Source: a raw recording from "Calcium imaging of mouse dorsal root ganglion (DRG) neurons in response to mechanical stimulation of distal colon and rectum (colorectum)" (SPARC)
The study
The authors keep mouse dorsal root ganglia (DRG) connected to the colorectum ex vivo in warm Krebs solution, and image sensory neurons while stimulating the colorectum mechanically (distension, mucosal shear) and then chemically, to characterize colorectal afferents and locate them among ganglia.

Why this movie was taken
It is one of many recordings across ganglia, mice and stimuli; nobody chose it for what it shows. It films a T12 ganglion of a male mouse, 25.8 weeks, saline group. VGLUT2 neurons express GCaMP6f (brighter when calcium rises); widefield. The file name suggests graded distension, 15 to 60 mmHg, but this is not certain; onset times are not recorded. Only a small share of a ganglion's neurons serve the colon. Top: fluorescence as deposited, reduced in size. Bottom: same field, aligned, each spot's rise over its baseline relative to its surroundings (black none, white 4%), lightly smoothed; it hides field-wide changes, and movement, focus shifts or debris can light it up. 175 frames, about 35 s (timing inferred from this mouse's other recordings), one kept in 12, so brief events can be missed. Scale unknown.

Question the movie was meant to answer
Do any neurons in this ganglion change their calcium signal during the stimulus, and if so which and when?

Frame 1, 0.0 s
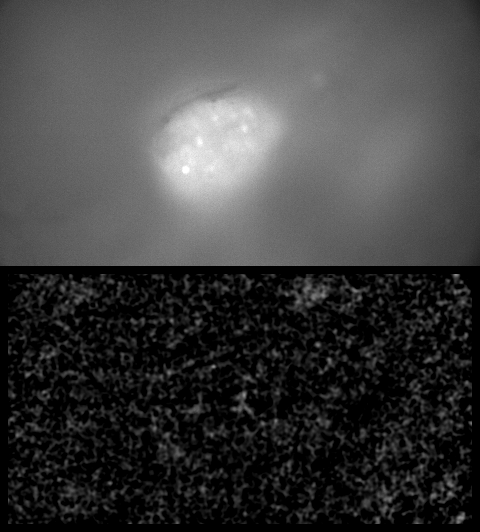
The T12 ganglion holds the cell bodies of sensory neurons whose axons run to the periphery and the spinal cord. A small share of them should reach the colon, through the splanchnic nerves. When the colorectal wall is stretched, mechanically gated channels in their endings depolarize the fibre and spikes travel past the ganglion, also invading the soma. There, voltage-gated channels admit calcium, which GCaMP6f in VGLUT2 neurons reports within a fraction of a second. A train of spikes should therefore brighten one soma while its neighbours stay flat. The recording probably tests graded distension, which could separate low-threshold from high-threshold afferents, the latter including likely nociceptors.

The ganglion now looks at rest. It glows as a compact oval, because VGLUT2 is expressed by most DRG neurons and widefield light blends their packed somata. A few cells stand out, one of them small, round and very bright; a single frame cannot tell high resting calcium from heavy indicator expression or an unhealthy cell. Relative to baseline, no soma shows a clear rise: the faint, irregular patches within the ganglion barely exceed noise, and a broader one lies outside it, so probably reflects tissue movement or focus rather than firing.

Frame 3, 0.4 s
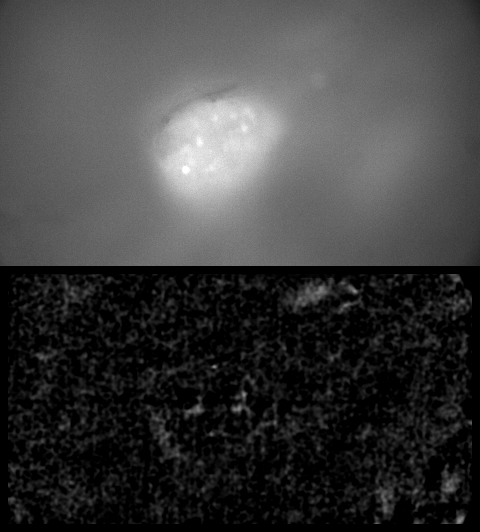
The ganglion's neurons are at rest: no soma brightens between 0 and 0.4 s. The tissue is still as well, holding its position to well within a tenth of a soma diameter. Two small patches inside the ganglion look more distinct, but mainly because noise falls after the first frame. They are irregular, lie beside bright somata and coincide with the edges of ring-shaped marks on the optics, probably dust. A spike train should instead fill one whole soma and rise above its baseline within a few tenths of a second. The patches outside the ganglion, where no somata are resolved, hardly change in strength.

A large stretch of the colorectum would be expected to tug on the ganglion through its nerve, so this stillness suggests that distension has not begun, though a weak stimulus is not excluded. Silence alone could not tell, because there may be no colonic afferents among the cells in focus.

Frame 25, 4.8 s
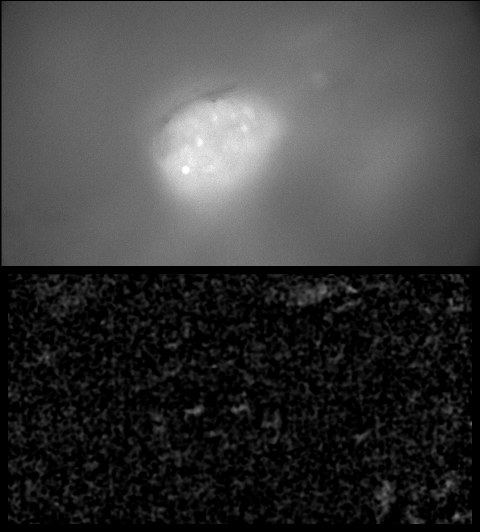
One neuron shows a brief calcium rise during this otherwise quiet interval. It lies near the ganglion's margin opposite the dark fold. At 2.6 s a soma-sized spot there jumps by about 1.5% and fades over roughly a second, while the tissue is still. An abrupt rise and slower fall fit one or a few spikes admitting calcium, since GCaMP6f in DRG somata takes 1-2 s to recover after a single spike (PMC6513768). The rise is close to the noise and touches one of the inner patches, so alone it is weak evidence. The two inner patches themselves hold a nearly constant strength and fill no cell body, as fixed optical marks would.

At 4.8 s the ganglion is displaced for the first time, by about a quarter of a soma diameter, and the inner patches, the band along the margin and the patches outside all dim together. That is mechanical. Distension of the colorectum may be starting to pull on the nerve, but gut contraction or bath flow could do the same.

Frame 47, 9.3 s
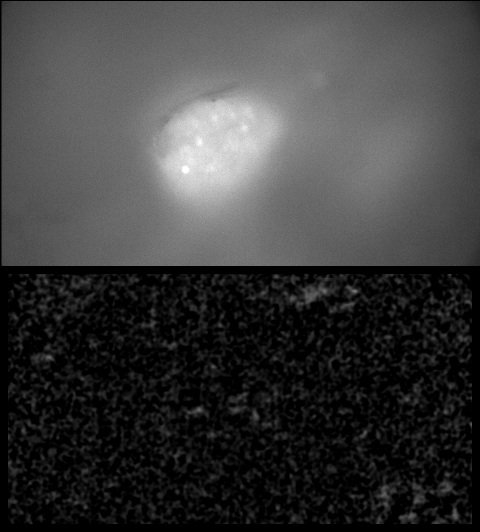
The neuron near the margin opposite the dark fold raises its calcium again at 8.6 s, about six seconds after its first rise. It jumps by about 1.5% in a single sample and is still slightly raised at 9.3 s, appearing as a faint speck beside one of the inner patches. The same abrupt rise and slow fall in the same place make a few spikes in this cell more likely. The tissue has been displaced since 4.8 s without change, so movement does not explain the timing.

No other soma fills in, and none stays bright. The displacement is small and held almost constant for more than four seconds, as a mild distension step would hold it. If so, this step recruits no sustained firing among the neurons in focus: the single brief rise comes nearly four seconds after the displacement began, so it is not tied to its onset. Low-threshold colonic afferents may be absent here, or too sparse or too deep to detect against the out-of-focus glow. The inner patches stay weak and mark the optics rather than cells.

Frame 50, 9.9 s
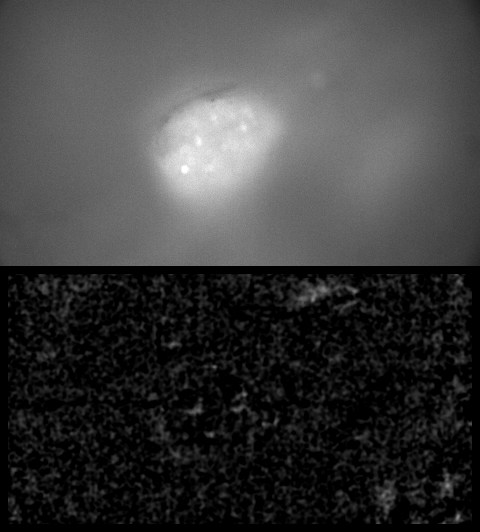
The tissue relaxes back to its original position between 9.5 and 9.9 s, about five seconds after it was first displaced, and no neuron starts a new calcium rise. Release of a held distension step would do this: earlier recordings in a similar preparation used 5 s steps between 15 and 60 mmHg (PMC6513768). A gut contraction that relaxed could look the same. No soma brightens at the release, so no neuron in focus signals the end of stretch. The neuron opposite the fold is losing the last of its small rise from 8.6 s.

The two inner patches become thinner and more angular, a faint speck emerges at a dim soma beside the brightest cell, and patches in the surrounding tissue sharpen. All of them were also present before 4.8 s, when the tissue lay in this same position. They therefore follow position rather than firing. The speck does not fill the dim soma and gives no support for activity there.

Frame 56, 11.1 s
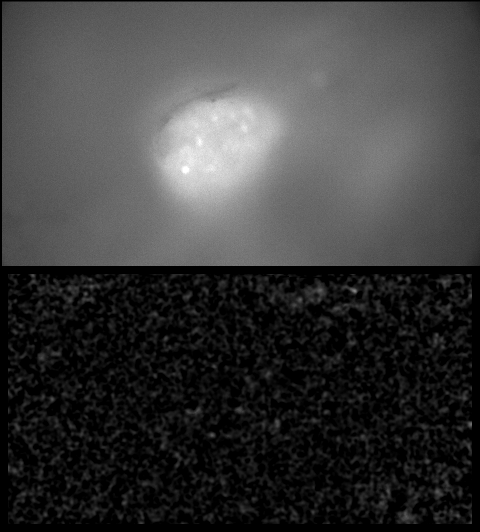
The ganglion's neurons show no calcium response, and what changes here is mechanical. The tissue rests at its original position until 10.7 s, with the inner patches nearly steady. From 10.9 s it is pulled away again in the same direction as at 4.8 s, and by 11.1 s the inner patches and those in the surrounding tissue have faded together. Calcium clearance in a soma would dim that soma alone and would take longer, as GCaMP6f in DRG somata needs 1-2 s to recover after a spike (PMC6513768). The patches are better explained as optical marks that show up only at certain tissue positions.

The speck beside the brightest cell fades in the same way and fills no cell. The second pull begins about six seconds after the first, following a rest of about one second. Repeated holding and release suit a stepped distension better than steady bath flow, although rhythmic gut contraction remains possible. No neuron answers its onset so far.

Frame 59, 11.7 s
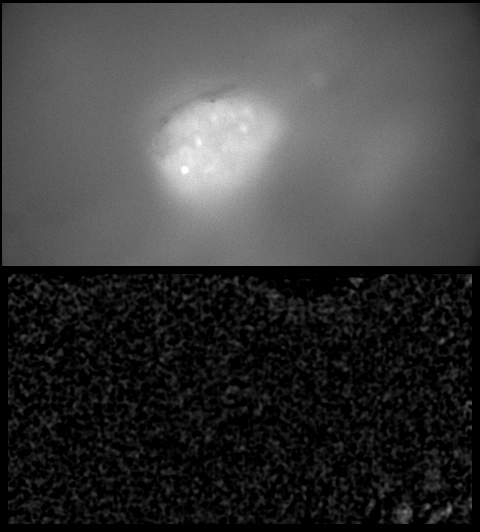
The second pull on the ganglion grows between 11.1 and 11.7 s and becomes about twice as large as the first, reaching nearly half a soma diameter from the starting position. The neurons do not respond: no soma brightens as the tissue is drawn out. If this is the next distension step, its rising edge recruits no neuron in focus, whereas a dynamic, rapidly adapting afferent would be expected to fire at just this moment.

The last traces of the two inner patches and of the speck beside the brightest cell are lost, as expected for marks that depend on tissue position. A faint, incomplete ring appears near a bright soma; it fills no cell and follows the outline of an optical mark.

Away from the ganglion, one peripheral region falls progressively below its surroundings. No somata are resolved there, so a change in tissue position or illumination is likelier than neural activity. Gut contraction could still cause the pull, but two holds of increasing size fit graded distension.

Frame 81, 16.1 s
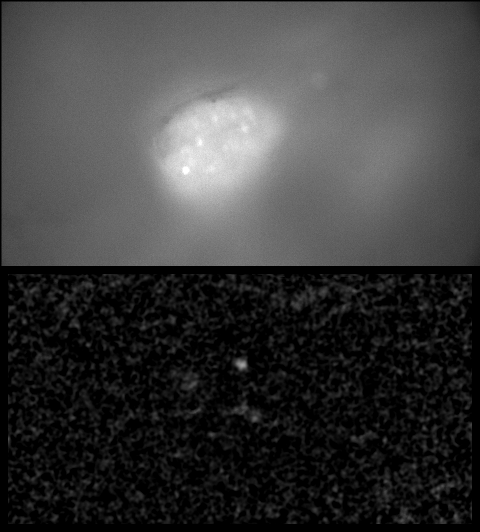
A neuron at the ganglion's margin, near the end of the dark fold, fires in short bursts: its soma-sized spot rises by about 2-2.5% around 13.1 s, again at 14.7 s, and a third time from 15.9 s. The first two rises come and go while the tissue is held still in its displaced position, and the third begins just before the tissue starts back at 16.1 s. Movement of the nearby edge therefore does not explain them. A few spikes per episode, each followed by calcium clearance, fit well.

A second cell joins at 15.9 s. The neuron opposite the fold, already seen at 2.6 and 8.6 s, jumps by about 1.4%; this is the weaker patch at 16.1 s. A diffuse inner patch also grows from about 14.5 s, by under 1%, and could be a neuron out of focus.

The displacement lasted about five seconds and was larger than the first, consistent with a second distension step. The margin neuron's bursts begin well over a second after it started and do not follow its plateau, so they could be weak, irregular recruitment or spontaneous firing.

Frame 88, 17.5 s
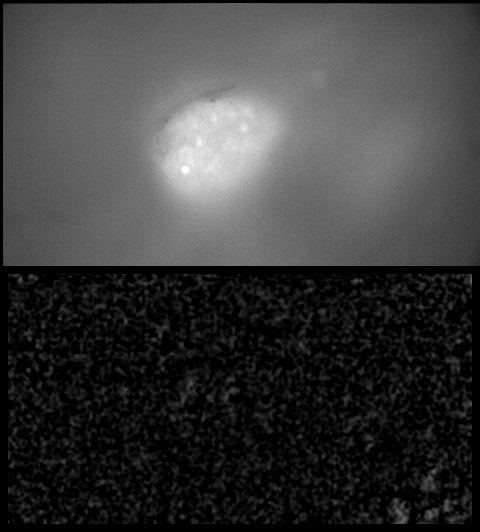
The margin neuron clears the calcium from its third burst while the tissue lies still. Its spot falls smoothly from 15.9 s and reaches baseline by about 16.9 s, with a time constant near 0.5 s. That shape, at a fixed tissue position, is what a soma buffering and extruding calcium should give, and it fits the 1-2 s recovery reported for GCaMP6f in DRG somata (PMC6513768). It makes an edge moving in the nearby fold unlikely. The neuron opposite the fold fades over about the same period.

The tissue has dropped back most of the way since 16.1 s, and a patch beyond the ganglion strengthens and then vanishes with its position. At 17.5 s the ganglion is pulled away once more. The diffuse inner patch fades more slowly and fills no resolved soma.

No neuron sustains a rise. The bursts resemble intermittent firing rather than the prolonged discharge expected from a strongly driven, slowly adapting colonic afferent, and the cell is silent as the new pull starts.

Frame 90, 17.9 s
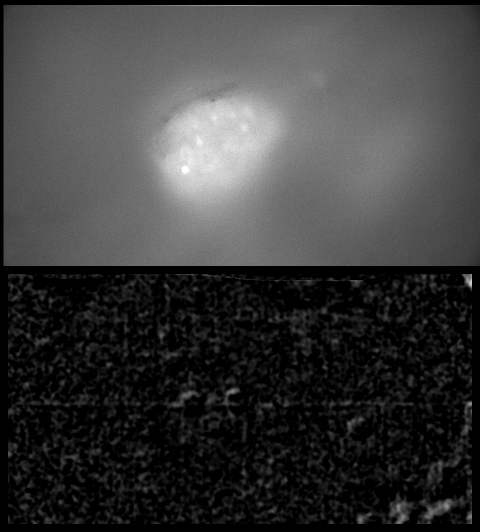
The ganglion is pulled a third time, further than before, and its neurons show no response to the onset. The pull starts at 17.5 s and by 17.9 s the tissue lies about three quarters of a soma diameter from where it began. The candidate at the margin stays quiet, and no soma brightens as the tissue is drawn out.

The three pulls start about 6.4 s apart, the first two lasted about five seconds each, and each is larger than the last. That regular, graded sequence is what stepped distension should produce, and it is harder to obtain from bath flow or spontaneous gut contraction. The pressure itself is not recorded.

The inner patches return at once as thin crescents, with a similar one in tissue beyond the ganglion where no somata are resolved. Each has a darker area on the same side and none fills a cell body, whereas spikes should raise calcium throughout a soma's cytosol. With the straight camera line that appears alongside them, they are probably fixed optical marks carried across the stabilized tissue. Weak firing beneath them could be missed.

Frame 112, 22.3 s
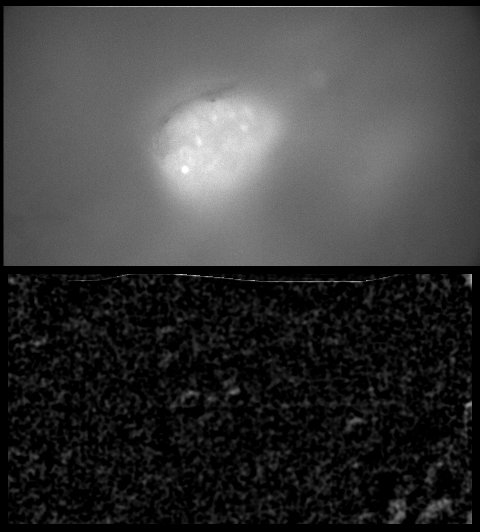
The margin neuron fires once more during the third pull, and the neuron opposite the fold fires almost together with it. The margin spot reappears at 18.7 s, about 1.5% above baseline, and is gone by about 19.5 s. The opposite neuron jumps at 18.9 s by about 1% and fades over roughly a second or two. The tissue is held steady at this time, so both fit brief spiking. Neither cell stays active through the hold, and the opposite neuron has now fired before, during and between pulls, which points to slow spontaneous firing rather than distension.

No soma shows the seconds-long calcium expected from a slowly adapting afferent held above threshold. A pull this large, if it is the third distension step, therefore recruits no sustained discharge among the neurons in focus.

The tissue stays displaced through 22.3 s, with a small further shift near 20 s. The crescents and the camera line keep their places throughout, as fixed optical marks would.

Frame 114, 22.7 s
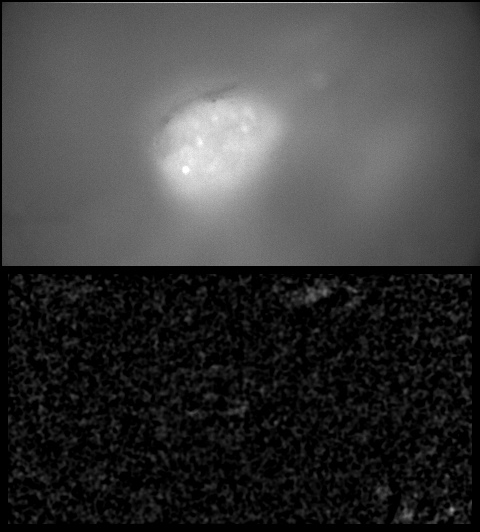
The ganglion is released from its third displacement between 22.3 and 22.5 s, about five seconds after it was drawn out, and no neuron changes its calcium at the release. The candidate at the margin stays quiet, and no soma in focus signals the fall in tension.

The tissue does not return fully: it stops well short of its starting position, and short of where it lay after the two earlier pulls. Nerve and connective tissue creep under repeated stretch, so a growing residual displacement after each hold would be expected if the colorectum is pulling on them. A drift of the preparation could add to it.

The inner crescents, the one beyond the ganglion and most of the camera line vanish with the release, and very faint marks on the opposite side replace the inner ones. A soma clearing calcium would dim in place, so these follow tissue position. A broad patch in the tissue away from the ganglion brightens, but no soma is resolved there.

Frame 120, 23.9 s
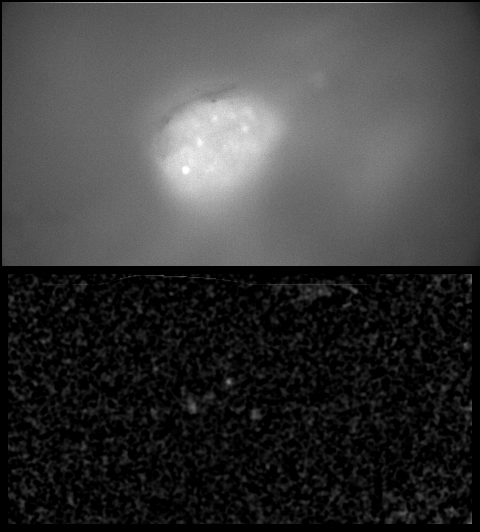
Two neurons inside the ganglion begin to raise their calcium at 23.7 s, while the tissue is still at rest. The first is a compact spot, about the size of a small soma, that rises by about 2%. The second lies beside another bright soma and rises by about 1.5%, inside what looks like an irregular patch. Both stand well above the noise. Spikes admitting calcium through the somata's voltage-gated channels are the likeliest cause, because no displacement is measurable up to 23.9 s.

At 23.9 s the neuron opposite the fold also jumps by about 1.5%, its fifth brief rise. Its earlier episodes were unrelated to the pulls, so its timing here may be chance.

The interval since the last pull began is now more than six seconds, so another would be due. A rising pressure might reach afferent endings slightly before it moves the ganglion, but the two inner neurons could also have started spontaneously. Their rises should outlast a moment's noise if they are real.

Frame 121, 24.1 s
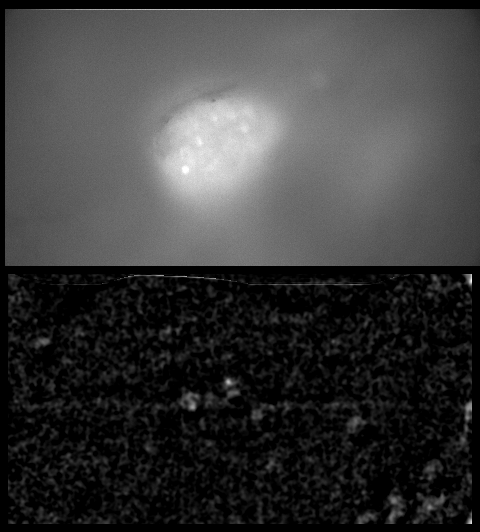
The two neurons inside the ganglion keep raising their calcium as the tissue is pulled a fourth time, and most strongly: the first is about 2% above baseline and the second about the same at 24.1 s. The local fluorescence of each cell rises against its neighbours, so these are not products of the comparison with baseline alone. Both started about 0.4 s before this movement, which favours firing over a displaced mark.

The pull carries the ganglion more than a soma diameter from its original position and comes about 6.6 s after the third. A series of four increasing holds would match distension steps of rising pressure, with this one the strongest. High-threshold colonic afferents respond only to noxious distension, so recruitment at this point would suit them, but two cells starting together could also be coincidence.

A bright streak with a dark partner appears beside the first spot, and new patches arise beyond the ganglion where no somata are resolved. They are fixed optical marks carried across the tissue. The neuron opposite the fold is already fading from its own brief rise.

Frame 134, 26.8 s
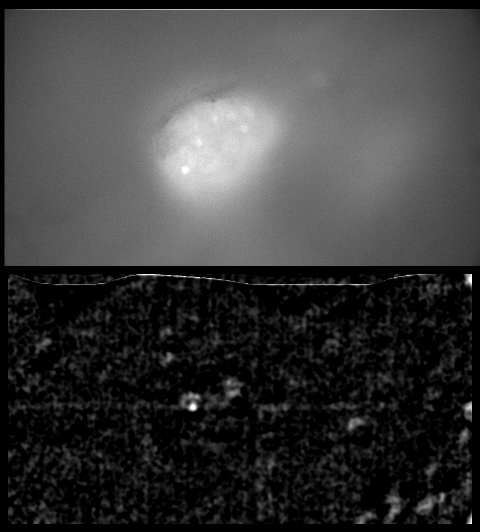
Two neurons inside the ganglion hold raised calcium during the fourth and largest pull, the clearest activity in the recording so far. The second climbs to about 4% by 24.9 s and stays there to 26.8 s, although the tissue is nearly still after 24.5 s. A climb of about a second to a plateau suits sustained firing whose calcium transients summate. The first stays at about 2-3% until about 26 s and then falls to near baseline by 26.8 s, as in a cell that fires for two seconds and stops. Displacement is unchanged when it begins to fade, apart from a small step near 26.6 s.

A displaced optical mark is now unlikely for either. The crescents and line beside them keep their strength while the spots change, and the mark next to the second spot is a dark ring without a bright centre.

One cell outlasting the other would suit a slowly and a more rapidly adapting afferent driven by the same strong distension. Splanchnic afferents with thresholds above 40 mmHg are known (PMC6288476), but whether either cell serves the colon is not shown.

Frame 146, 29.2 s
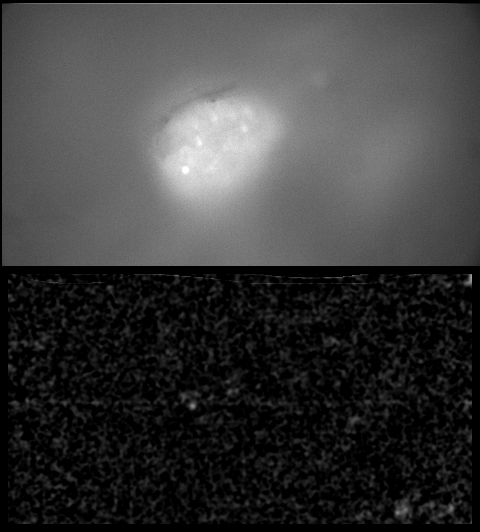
The second inner neuron begins to lose its calcium before the tissue is released. Its rise of about 4% holds until 28.0 s and falls to less than half by 29.0 s, while the ganglion is still held in place and the neighbouring marks barely change. Firing that slows during a held stimulus, as in adaptation, followed by calcium clearance, would give this. At 29.2 s the ganglion drops back and the crescents and line collapse, yet the spot remains in place at nearly 2%, as calcium in a soma should and a displaced mark should not.

The first inner neuron fires again meanwhile: its spot rebounds to more than 2% at 28.0 s for under a second. A brief second burst in the same cell, during a still hold, supports a neuron rather than an optical mark.

The hold lasted about five seconds, like the earlier ones. A rise of about four seconds confined to the strongest pull resembles a high-threshold afferent, but a single event of this kind cannot separate it from a spontaneous burst.

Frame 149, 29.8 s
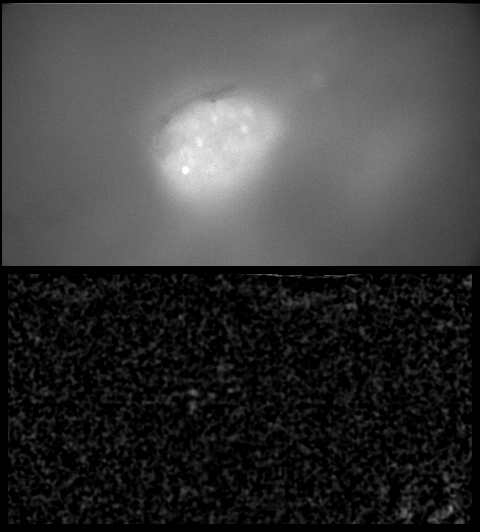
The second inner neuron continues to clear its calcium after the tissue has been released, falling from nearly 2% at 29.2 s to around 1% by 29.8 s in the same place. Since its firing slowed at about 28 s, its calcium has declined with a time constant near one second, in keeping with the 1-2 s recovery of GCaMP6f in DRG somata (PMC6513768). The tissue is now still, so settling cannot account for this slow tail.

A faint spot just above it brightens at 29.6-29.8 s, by about 1%. It could be a few spikes in a neighbouring neuron, but it is brief and lies near one of the optical marks, so this is a guess.

The marks beyond the ganglion and the camera line fade as the tissue rests at its new position, again short of where it began. No neuron shows a new strong rise after the release, so nothing here fires when tension falls.

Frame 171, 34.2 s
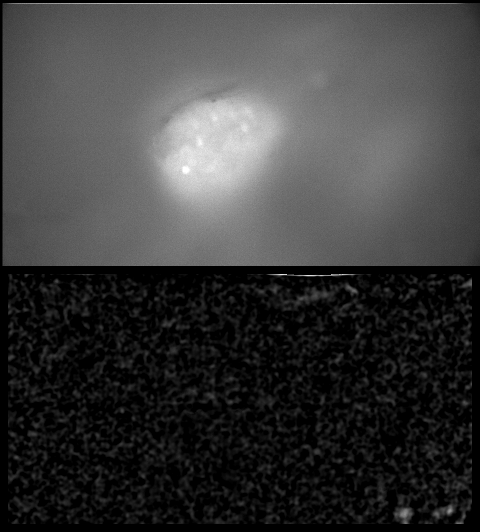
The ganglion is mostly quiet after the fourth pull, with the tissue still throughout, but two neurons show further brief calcium rises. The neuron opposite the fold rises at about 30.2 s by about 1%, its sixth episode, and fades in about a second. The second inner neuron, having lost most of its earlier calcium by about 31 s, rises again at 31.8 s to about 1.5% and fades over roughly a second. No movement accompanies either, which confirms that both spots can brighten without a displaced mark.

The second inner neuron is therefore active without a pull. Its later firing could be an after-discharge following strong stretch, or this may be a spontaneously active cell whose long burst happened to fall on the largest pull.

By 34.2 s no soma is clearly above baseline. Peripheral patches without resolved somata strengthen slowly, probably through drift or uneven illumination. No neuron has shown graded, repeated responses that would encode distension pressure, and the inner neuron's burst from 23.7 to about 29 s remains the best candidate for a response.

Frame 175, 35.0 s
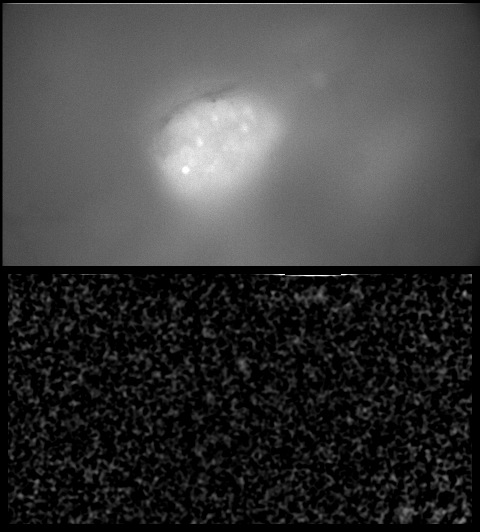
The margin neuron near the end of the dark fold fires briefly once more. Its soma-sized spot is absent at 34.6 s, about 2% above baseline at 34.8 s and weaker at 35.0 s. It lies exactly where this cell flickered at 13.1, 14.7, 15.9 and 18.7 s, so a few spikes admitting calcium into the same soma explain all five episodes. The tissue has not moved since 29.2 s, so the fold's edge cannot account for this one. Its decay is cut off by the end of the recording, where noise also rises.

About 16 s separate this episode from the last. The cell fired during the second and third pulls, stayed silent through the first and the largest, and fires now with no pull at all. That pattern suits sporadic spontaneous firing better than an afferent driven by distension. The second inner neuron, with its long burst at the largest pull, remains the better candidate, though it too has fired without one. Neither can be identified as a colonic afferent.

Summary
T12 sensory neurons connect the periphery to the spinal cord; a few should serve the colon. Stretch opens mechanically gated channels in their endings, and spikes that invade the soma admit calcium, which GCaMP6f reports. The ganglion was pulled four times, from about 4.8, 11, 17.5 and 24.1 s. Each pull lasted about five seconds and was larger than the last, as graded distension should produce. Most VGLUT2 neurons never responded. Two neurons inside the ganglion raised their calcium from 23.7 s, just before the largest pull: one for about two seconds with a brief second burst at 28.0 s, the other to a plateau of about 4% that declined from 28 s. Two more fired briefly and irregularly: a margin neuron (13.1, 14.7, 15.9, 18.7 and 34.8 s) and one opposite the fold (2.6, 8.6, 15.9, 18.9, 23.9 and about 30.2 s). The crescents and the line crossing the field were fixed optical marks.

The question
Yes: at least four neurons change their calcium signal, but none is proved to be distension-evoked. The best candidate is the second inner neuron, clear at 26.8 s and absent at 11.1 and 17.9 s, during smaller pulls. It rose in place, faded before the tissue was released and left a tail afterwards, which a displaced mark or edge would not do. It would suit a high-threshold afferent. However, it also rose at 31.8 s without a pull, and in a mucosal-shear recording of this ganglion the same spot brightened late, without movement. The margin and opposite neurons fire without regard to the pulls, so they are probably spontaneously active. Pressure was not recorded, and undetected firing is not excluded.

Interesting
1. The ganglion's displacement may date the stimulus. It grows from about a quarter to just over one soma diameter, and relaxes less completely each time. Another probable distension recording of this mouse also shows four growing steps, one named as distension from another mouse shows rising steps too, and shear recordings of this ganglion do not. The 5 s holds match earlier protocols (PMC6513768). Confidence is high for the steps, moderate for their cause. Compare them with logged pressure, and relax the gut with nifedipine.

2. Both inner neurons started about 0.4 s before the largest pull. Pressure might reach the endings before it moves the ganglion, or the timing may be chance. Confidence in firing is good, in distension as its cause low. Repeat the strongest step many times, recording every frame, with a calcium-insensitive reference.

3. The neuron opposite the fold fires every 3-7 s. The same spot also fires repeatedly in a distension recording at another depth and in a shear recording, so spontaneous pacing is likely. Whether spikes begin in the soma or in the periphery is unknown. Block the nerve peripherally, then add tetrodotoxin with a NaV1.8 blocker.

